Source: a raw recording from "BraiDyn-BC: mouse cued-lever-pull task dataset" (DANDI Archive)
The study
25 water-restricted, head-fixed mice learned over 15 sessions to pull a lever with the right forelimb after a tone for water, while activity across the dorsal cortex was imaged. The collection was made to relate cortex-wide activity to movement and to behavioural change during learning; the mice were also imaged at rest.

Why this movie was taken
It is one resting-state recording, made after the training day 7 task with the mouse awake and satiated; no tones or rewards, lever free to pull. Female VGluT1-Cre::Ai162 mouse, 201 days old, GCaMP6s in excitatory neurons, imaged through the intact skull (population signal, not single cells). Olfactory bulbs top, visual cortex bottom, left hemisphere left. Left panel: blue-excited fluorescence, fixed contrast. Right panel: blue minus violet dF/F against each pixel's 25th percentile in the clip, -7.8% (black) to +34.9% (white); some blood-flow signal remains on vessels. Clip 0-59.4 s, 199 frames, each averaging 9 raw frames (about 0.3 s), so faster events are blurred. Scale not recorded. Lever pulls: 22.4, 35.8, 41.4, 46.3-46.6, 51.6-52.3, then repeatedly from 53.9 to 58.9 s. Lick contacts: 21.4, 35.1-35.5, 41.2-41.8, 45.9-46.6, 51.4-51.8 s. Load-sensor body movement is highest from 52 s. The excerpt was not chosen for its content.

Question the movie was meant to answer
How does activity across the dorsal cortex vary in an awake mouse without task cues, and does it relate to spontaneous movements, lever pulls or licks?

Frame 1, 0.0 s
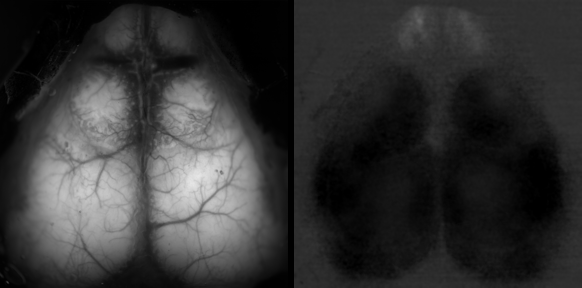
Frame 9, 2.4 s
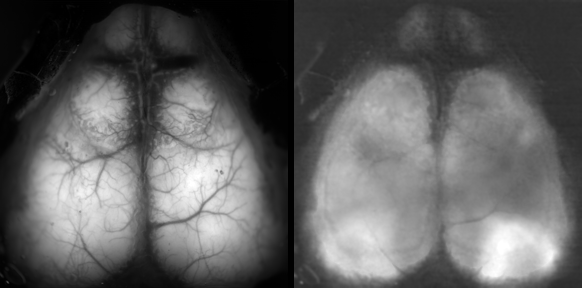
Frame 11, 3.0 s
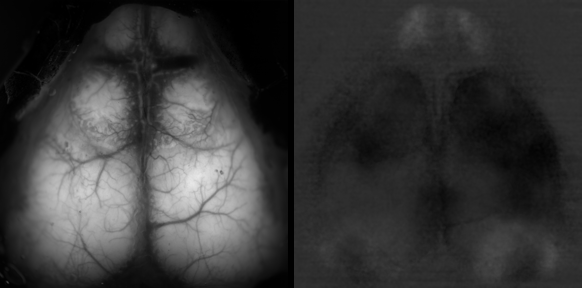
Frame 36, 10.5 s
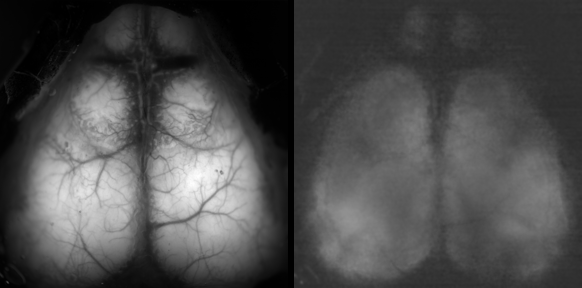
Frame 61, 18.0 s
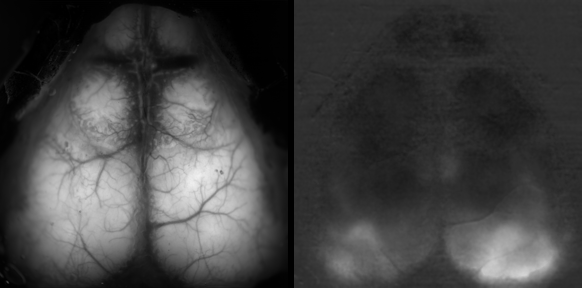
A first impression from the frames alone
A quasi-rhythmic train of large, brief bilateral activations that collapse faster than GCaMP6s decay readily allows. Seen: nine bilateral activations in the first 15 s, on average about 1.7 s apart and roughly half a second wide, most followed by a trough below baseline, with no lick or pull and low body movement. The train weakens after 11.4 s and stops; single events of this kind return at 27.0, 31.5 and 48.9 s. The raw fluorescence falls too, so violet subtraction did not create the collapses. Established: some GCaMP6 lines show brief, large, bilateral cortical events, and quiet or drowsy cortex can show slow synchrony. Inference: this may be abnormal, interictal-like synchrony in a VGluT1-Cre::Ai162 mouse or an unusually strong slow rhythm. The earlier notes report that comparable clips from two other mice of this line lacked events this brief and large. Either answer matters for reuse of these recordings, because such events would dominate correlation maps.

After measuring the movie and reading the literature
Brief cortex-wide flashes in a quiet mouse
While sitting still, one mouse had a 15-second train of nine brief, large bursts of activity across both halves of its cortex, about one every 1.7 seconds; this movie cannot tell whether they are an unusually strong drowsy rhythm, which I slightly favour, or small epilepsy-like discharges.

What is untested comes first: no LFP, pupil or face video, or unaveraged frames could be examined, so the cause of these events is not shown.

What is seen is clear. In the first 15 s of this rest clip the dorsal cortex lights up nine times in both hemispheres, about every 1.7 s (1.2-2.4 s, CV 0.22). Each burst raises the cortical mean by 11-24% and is 0.45-0.71 s wide. Three single bursts follow, making 12. Within this clip they form a separate group: every peak of at least 6% narrower than 1.5 s is also narrower than 0.75 s. The train occurs in 1 of 6 movies. Single events this narrow and tall occur once in the five others, in the same mouse.

They are real fluorescence. The blue panel alone shows them, a violet proxy barely moves, the olfactory bulbs do not follow, and the image does not shift. Averaging to 0.3 s cannot make them but hides their true duration, and the clip begins inside the train.

One claim of the first reader fails. How fast the signal falls depends on how dark silent cortex would be; the corrected half-decay is 0.27-0.53 s for 10 of 12 events with a shallow floor and longer with a deeper one, within the published range for a GCaMP6s line. Blue alone reaches 0.20 s, so a fast fall is not excluded either.

Two explanations remain close. I slightly favour an exaggerated slow rhythm of a still, satiated, perhaps drowsy mouse (about 50%): the train lies in a still period, its map matches the rest of the clip, two other days of this mouse and mouse 99 (r 0.80-0.93), and burst size and visual-cortex participation vary, with 2 of 9 maps unlike the rest. But stillness is not enough: the equally still stretch at 16-20 s lacks the rhythm, and the quiet-over-active difference appears only in mouse 127, not in the three other mice. The map also fails to match the two other resting mice. These results raise the rival, interictal-like discharges known from several GCaMP6 lines (PMC5604087), to about 37%: brief, bilateral, mostly anterolateral, refractory, and confined to one of four mice.

The source paper says its animals showed no signs of aberrant short-duration, large-amplitude activity, citing Fig. S2, which I could not view. Neither kind of event is new; what is left is one candidate recording in a genotype absent from the 2017 incidence tables. Because it would dominate correlation maps of this clip, users should plot width against prominence on the unaveraged frames of mouse 127, with its pupil and face video, before using its rest sessions.

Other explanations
(1) Interictal-like events: about 37%. FOR: 12 of 12 narrow tall peaks form a cluster within this clip; bilateral; 7 of 9 train events anterolateral with weaker V1, as published; spacing never below 1.2 s; no overt behaviour; concentrated in one mouse (13 of 13 events over 3 of its clips, 0 in 3 other mice); Cre plus tTA-driven sensor. AGAINST: 2 of 9 maps differ; amplitude varies twofold; 0.58 Hz train then sparse, against a published 0.1-0.5 Hz overall rate; map shared with mouse 99, which has no such event; the authors report none. A point event with half-decay 0.15-0.3 s would appear 0.48-0.62 s wide here, so width cannot decide. Needs LFP; not available.

(2) Unrecorded small movements (whisking, sniffing, face or eye): about 10%. FOR: the load sensor is given only as 2-s means. AGAINST: recorded actions give 1.8-2.8 s responses; bulbs do not follow. Needs face and eye video; not available here.

(3) Illumination, motion, splicing, subtraction or aliasing: about 3%. Rejected by checks.

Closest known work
Nearest: PMC5604087 (opened), interictal-like events in GCaMP6 lines. Same: large (>10% dF/F), brief, bilateral, mostly anterolateral, refractory spacing, no obvious behaviour, said to dominate correlations. Slc17a7-Cre;Camk2a-tTA;Ai93 1/5 mice; a GCaMP6s line (Ai94) 1/4, 0/3 with full-hemisphere imaging. Differs: Ai162 is not in its incidence tables; its events were stereotyped within a recording, LFP-verified, 0.1-0.5 Hz overall. Left as new: one candidate recording in a Ai162 mouse, without LFP.

PMC12307678 (opened): same dataset; says such events are absent.

PMC9653484 (opened): Thy1-GCaMP6s widefield across sleep and wake; transient cortical-pattern events of about 0.9 s, delta and slow-oscillation power, anterolateral against occipital patterns alternating in NREM. Differs: EEG-scored sleep; optical oscillations did not correlate with EEG delta; no such tall waking train in the passages read.

PMC6331430 (opened): review; large low-frequency activity in quiet wakefulness, reduced in activity. Here the state dependence held only in mouse 127.

PMC4177405 (opened): GCaMP6s half-decay 0.36-0.65 s in one transgenic line.

PMC6476345 (abstract only): delta and slow oscillation in synchronised states.

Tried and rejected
Illumination flicker, image motion, repeated frames, saturation, violet-subtraction artefact and aliasing: rejected. Claim that the fall beats GCaMP6s decay: depends on the assumed silent floor, compatible with published decay. One stereotyped map for all events: fails for 2 of 9. A topography unique to the train: fails within this mouse and against mouse 99, though it holds against mice 119 and 116. Stillness as a sufficient cause: fails (16-20 s) and the quiet-active difference does not generalise beyond mouse 127. Reanalysis of this dataset: none found; a candidate preprint had only abstract text. Ai162 source paper not found in open text. A check was a script error, rerun as a check. Not testable: 30 Hz frames, pupil and face video, EEG or LFP, other sessions.

